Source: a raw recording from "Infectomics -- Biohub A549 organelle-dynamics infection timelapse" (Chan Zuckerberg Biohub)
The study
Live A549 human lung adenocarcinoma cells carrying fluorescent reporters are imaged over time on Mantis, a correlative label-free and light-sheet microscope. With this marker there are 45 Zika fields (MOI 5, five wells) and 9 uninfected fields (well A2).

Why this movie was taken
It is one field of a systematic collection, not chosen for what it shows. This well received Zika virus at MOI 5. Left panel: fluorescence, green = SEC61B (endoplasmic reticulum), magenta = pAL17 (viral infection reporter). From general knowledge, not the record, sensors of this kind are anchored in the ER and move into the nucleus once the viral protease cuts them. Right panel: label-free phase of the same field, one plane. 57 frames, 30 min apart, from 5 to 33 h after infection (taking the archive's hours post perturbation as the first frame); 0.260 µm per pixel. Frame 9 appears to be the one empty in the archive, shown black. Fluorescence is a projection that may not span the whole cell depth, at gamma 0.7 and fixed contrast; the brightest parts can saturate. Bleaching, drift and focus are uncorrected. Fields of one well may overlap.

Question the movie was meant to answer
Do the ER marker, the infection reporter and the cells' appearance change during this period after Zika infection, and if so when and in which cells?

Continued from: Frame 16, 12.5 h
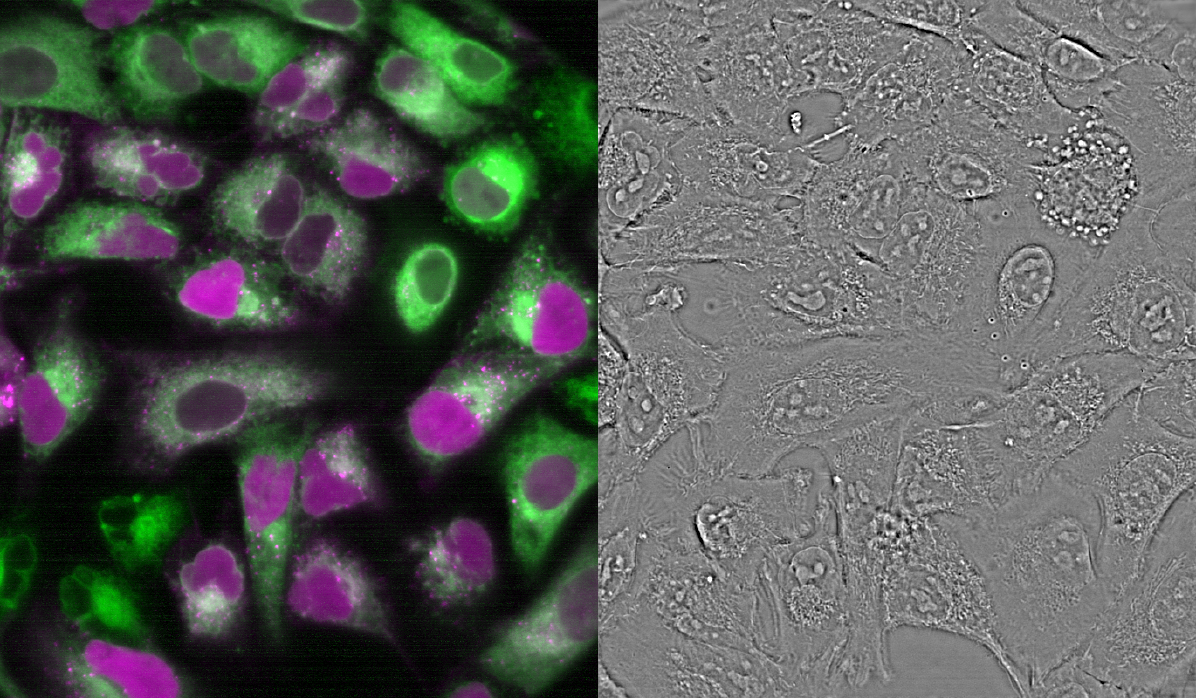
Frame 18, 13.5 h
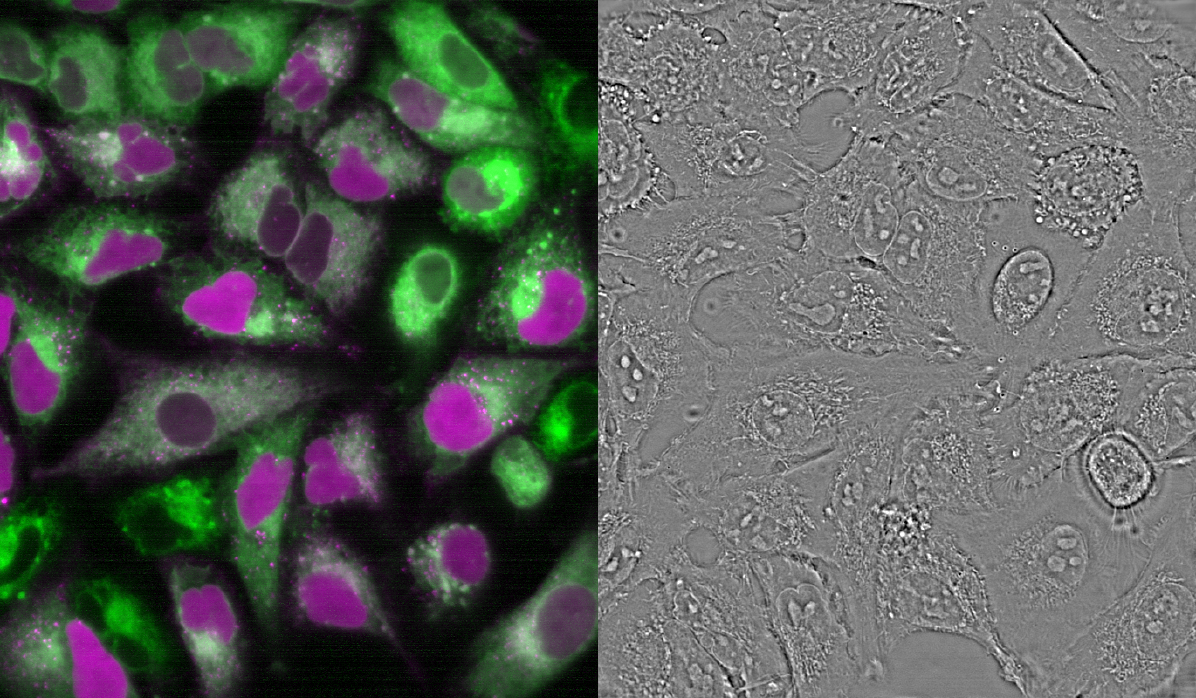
Reporter is shifting into nuclei across much of the field. The large cell above the lower-central daughters has climbed to roughly twice its 8.5 h density in a nucleus that has also enlarged, and both lower-central daughters gain further. By 13.5 h just over half of all nuclei hold at least twice the reporter around them, while in the uninfected well nuclear reporter remains slightly below its surroundings. Widespread protease activity is therefore likely. Part of the cytoplasmic fading is not viral, since reporter and puncta also fade there. The large spindle cell extends a process while its nucleus rounds and stays dim, so infection has not shown in every cell.

Cycling continues. At the upper left, a spread, reporter-poor cell rounds on retraction fibres by 13 h, its smooth nucleus replaced by an irregular gap in the ER, and by 13.5 h two daughters with ER-lined nuclei lie flattened in its place. At the right edge, a cell with modest nuclear reporter pulls into an angular shape by 13 h, then a sphere on retraction fibres. Its reporter no longer marks a nucleus, so mitotic entry is likely, but division is not yet seen.

The reporter-poor lower-left cell respreads around a large, ER-lined nucleus without dividing, which favours transient contraction over mitotic entry. SEC61B globules persist in its ER. The upper blebbing cell again loses many vesicles, though ER still indents its nucleus.

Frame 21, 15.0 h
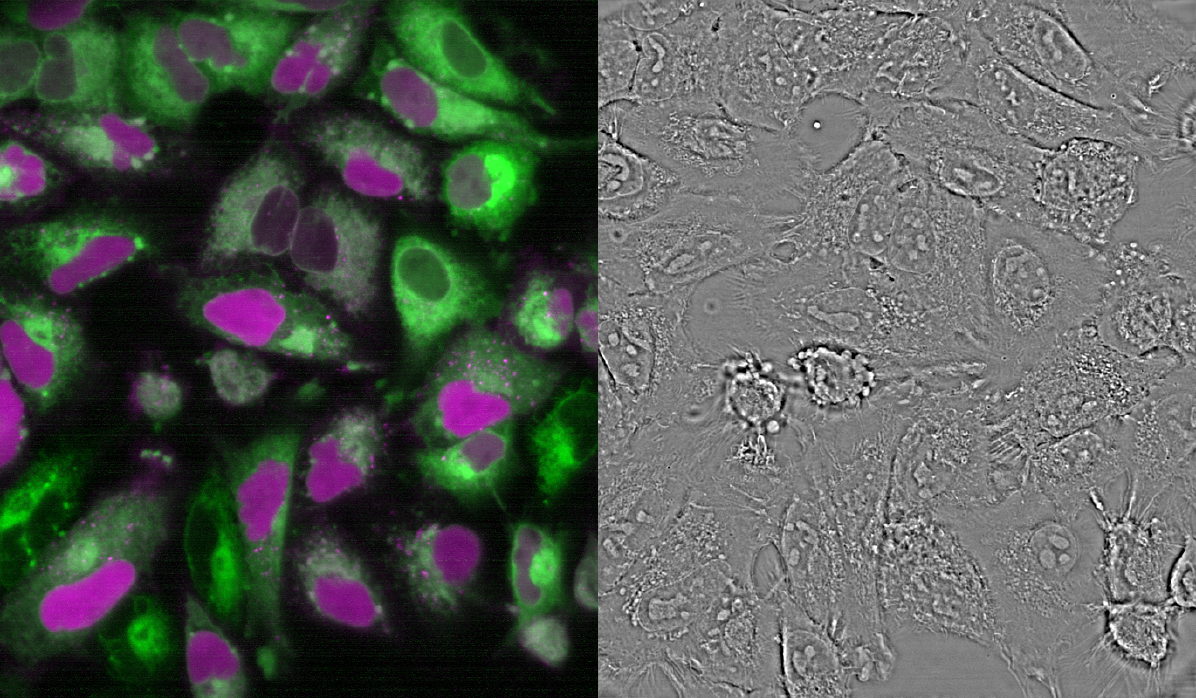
Division continues, now including a cell in which the protease has very probably been active. The right-edge sphere has split by 14 h; its respreading daughters keep a fine ER-containing bridge and regain modest nuclear reporter, confirming mitosis. The strong-reporter cell above, whose nucleus gained reporter between 10.5 and 12.5 h, loses its nuclear signal into the cytoplasm at 14 h and rounds at 14.5 h; by 15 h two smaller cells hold reporter in nuclei again. Its nucleus was brighter than any seen in the uninfected well at this stage, so probable infection has not blocked division.

The large, dim spindle cell retracts at 14.5 h, its nuclear outline blurring in phase, and two blebbing bodies replace it at 15 h. These are probably daughters, as similar bodies proved to be earlier, though death remains possible. A dim lower-right cell goes from a ragged nucleus to a rounded body beside one of the right-edge daughters, with a second body at the field's edge, also probably dividing.

The lower blebbing-pair cell spreads and its nucleus enlarges, supporting recovery. In the nondividing cells that had gained, nuclear reporter levels off while the reporter around the nuclei keeps falling; about seven in ten nuclei now hold twice their surroundings.

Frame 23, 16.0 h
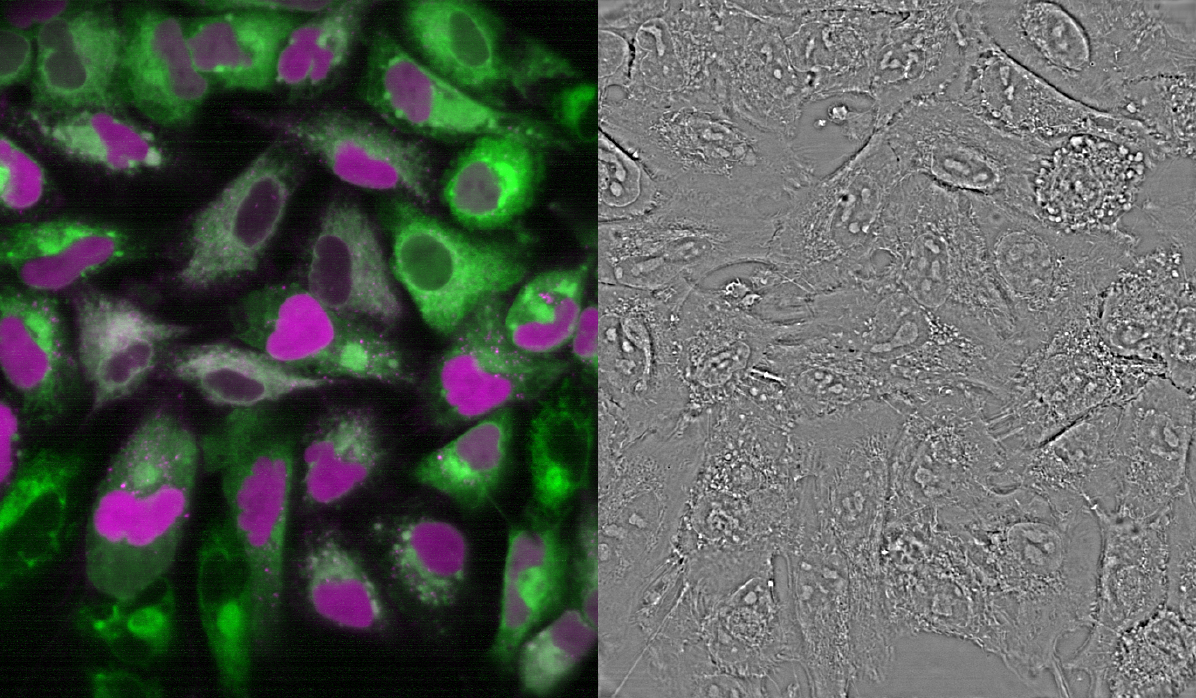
The large dim spindle cell did divide: its two blebbing bodies flatten by 15.5 h into angular cells with ER-lined nuclei, ruling out death. Their nuclei hold little reporter at 16 h, like their mother's, so passing through mitosis has not raised the signal. The dim lower-right cell divided too: one daughter, beside an older SEC61B-rich daughter of the right-edge division, rebuilds a reporter-bearing nucleus by 15.5 h and is still partly rounded at 16 h, while the other stays at the edge.

In the two most strongly reporting nuclei near these daughters, shape changes more than signal. One becomes heart-shaped; the other bends from a rod into a kidney whose notch faces a compact SEC61B mass ringed by reporter puncta. Zika replication vesicles gather on one side of the nucleus, at the microtubule-organising centre, in A549 cells (PMC13288479), so viral ER clustering could do this; ordinary ER gathered around the centrosome and pressing on a migrating cell's nucleus is the alternative. The nuclear signal has levelled off, as if most available sensor were already cut or new cleavage only offsets fading.

The upper blebbing cell rounds beneath larger vesicles around an intact nucleus, so its stress has returned. The dim nuclei, including those of both sister pairs from earlier central divisions, gain no reporter.

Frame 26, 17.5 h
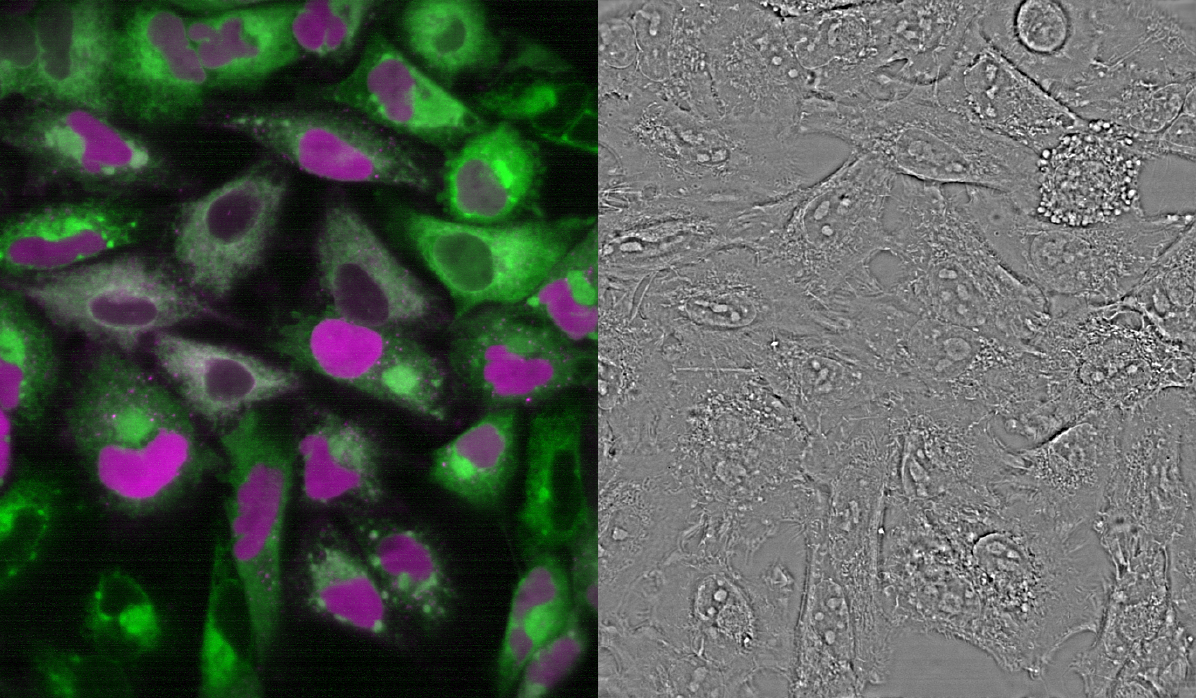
In the two strongest reporter cells, ER is concentrating into compact bodies, the best candidates so far for viral remodelling. Beside the kidney-shaped nucleus, the SEC61B mass enlarges and brightens from 16 to 17.5 h, even as the cell spreads again after shortening at 16.5 h, so thickness explains it less well than it did earlier masses. Its neighbour's mass persists well away from the nucleus, which smooths from a heart to an oval, so that body is not simply ER filling a nuclear notch. Both cells gained nuclear reporter hours earlier, and in other cells Zika replication compartments grow from ER clusters that appear from about 16 h (PMC10754076). Overexpressed ER proteins can also stack membranes, but cells in the uninfected well express the same marker and keep a diffuse reticulum. A reporter-poor lower-left cell has dense ER too, and could be infected without being able to report it.

The dim spindle cell's daughters continue recovering from mitosis: the left one's lobed nucleus becomes a smooth oval by 17 h, and both stay reporter-dim. I see no completed division and no clear rise in dim nuclei. At the upper right, a SEC61B-rich cell's nucleus rounds and shrinks, perhaps before mitosis. The upper blebbing cell stays covered in vesicles, its nucleus still intact.

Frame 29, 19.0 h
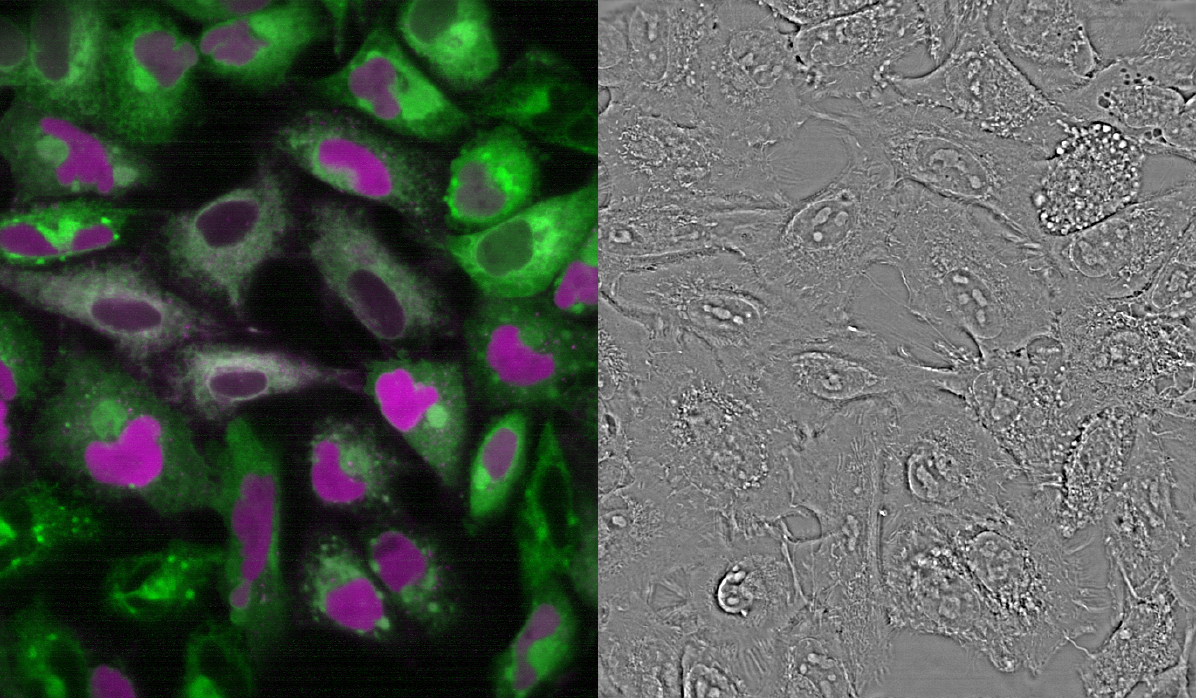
Compact ER and nuclear deformation increasingly go together in reporter-positive cells. In the cell whose SEC61B body lay well away from an oval nucleus, the body comes to the nucleus by 18.5 h as the cell changes shape, and by 19 h sits in a deep notch. The body persists through this move, as a discrete structure would, possibly ER gathered around the centrosome or remodelled by virus. The upper spindle cell's nucleus also bends around ER, and the left-edge elongated nucleus is pinched by it. Four reporter-dim cells, the two former spindle daughters and the two sisters from the 7 h central division, keep smooth oval nuclei and diffuse reticulum. The order fits infection: nuclei here gained reporter from about 10 h, and compact ER follows some hours later, sparing cells whose sensor still looks uncut.

The mass beside the kidney-shaped nucleus dims by 19 h, weakening my case for steady growth. The upper-right SEC61B-rich cell respreads undivided, so my mitosis suggestion was probably wrong. The upper blebbing cell's vesicles enlarge, while a reporter-poor lower-left cell loses its clear nuclear gap as a compact refractile body forms, perhaps early death.

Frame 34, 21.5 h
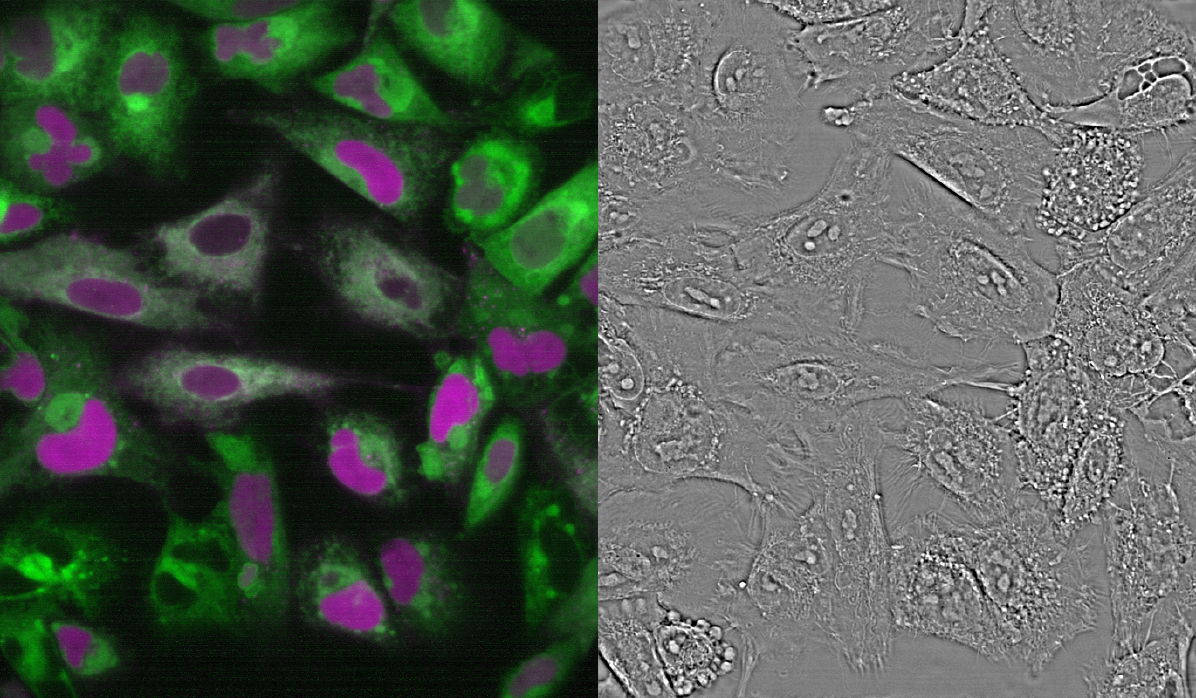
The two daughters of the large central spindle cell now switch from dim to reporting, a second, later group of protease-positive cells. In the left-central daughter and its tapered sister, nuclear reporter builds from about 20 h and is clearly stronger by 21.5 h, while the reporter around each nucleus falls. Neither divides and their ER-lined nuclei do not shrink, so re-import or compaction explains the rise poorly; gradual cleavage of sensor still held in their ER is likely. That the sisters turn on almost together, some ten hours after the first group, suggests that they inherited the same slow infection or were infected late, perhaps by virus from neighbours. The other sister pair, from the 7 h central division, stays dim, one even as its nucleus contracts.

In the strong-reporter cell with the notched nucleus, ER gathers into knobs from 20.5 h as the cell contracts and becomes granular; a bottom-left reporter-positive cell also retracts and blebs. This could be virus-induced damage, but reporter-poor cells bleb too. The left-central strong-reporter cell's ER body becomes brighter and sharply bounded.

The reporter-poor lower-left cell respreads around a clear nucleus, so my early-death suggestion was wrong.

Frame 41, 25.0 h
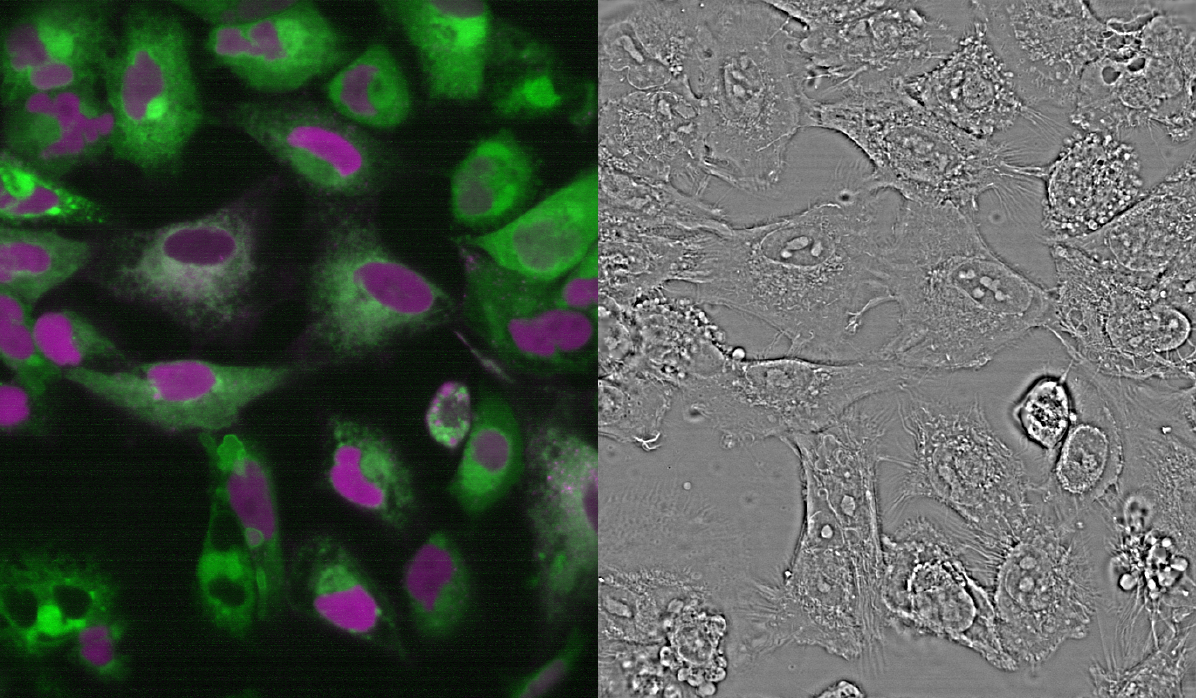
A third reporter-dim cell now shows likely viral protease activity. In the central-right daughter of the 7 h central division, nuclear reporter climbs from about 22.5 h to clearly stronger by 25 h while the crumpled nucleus reopens into a large oval, so compaction cannot explain the gain. The tapered spindle daughter's nucleus also keeps strengthening without division. The central-right cell's own sister, above the tapered cell, lags with only a slight gain, so even cells from one mother can reach this stage hours apart.

The contracting strong-reporter cell dies: by 23 h it is a cluster of refractile blebs with its nucleus collapsing, probably apoptosis. The bottom-left reporter cell blebs and its nucleus shrinks, probably following. A cell at the lower right with SEC61B but almost no reporter also fragments by 24 h. It may be infected without being able to report, so its death does not separate viral killing from other stress.

The left strong-reporter cell divides: it rounds into a sphere on retraction fibres at 23.5 h, reporter spread through it, and two blebbing bodies replace it at 24 h. By 24.5 h two smaller nuclei hold strong reporter, so this late stage still permits mitosis. Its compact ER body is not visible afterward. Mitosis rebuilds the whole ER, so this does not tell whether the body was viral.

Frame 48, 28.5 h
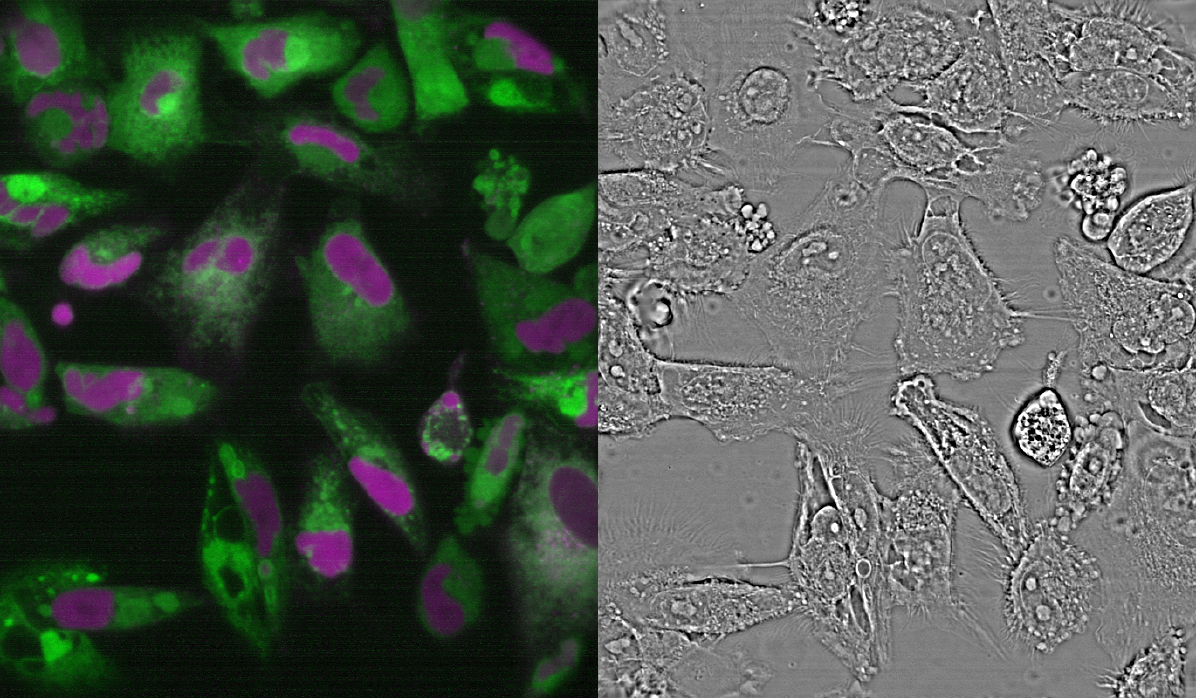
Suspected sensor cleavage now comes with nuclear folding and cell contraction. In the central-right cell, nuclear reporter remains high as the cell draws in, supporting sustained cleavage. Its upper sister now gains too: by 26 h the nucleus is larger than at 24 h and markedly denser, so the gain is real. From 27 h the nucleus shrinks and is two-lobed by 28.5 h, while its total reporter stays about level, so the later densening is mostly compaction. All four cells of the two late sister pairs have now gained. The tapered cell's oval nucleus indents by 25.5 h and becomes deeply grooved by 27 h, with SEC61B in the folds, while the cell shortens into a block. Viral ER or cytoskeletal remodelling may press on these nuclei, though uninfected migrating cells can fold theirs too.

The bottom-left reporter cell respreads around a larger nucleus, so my prediction of its death was wrong. In contrast, the upper blebbing cell, vesicle-covered on and off since 5 h, breaks into SEC61B-containing blebs by 27 h, probably apoptotic, and another low-reporter cell at the lower right blebs increasingly. Both carry little sensor, yet what remained lay mostly in their nuclei, as in cells whose sensor has been cut. Total brightness is therefore a poor guide to whether dying cells were infected.

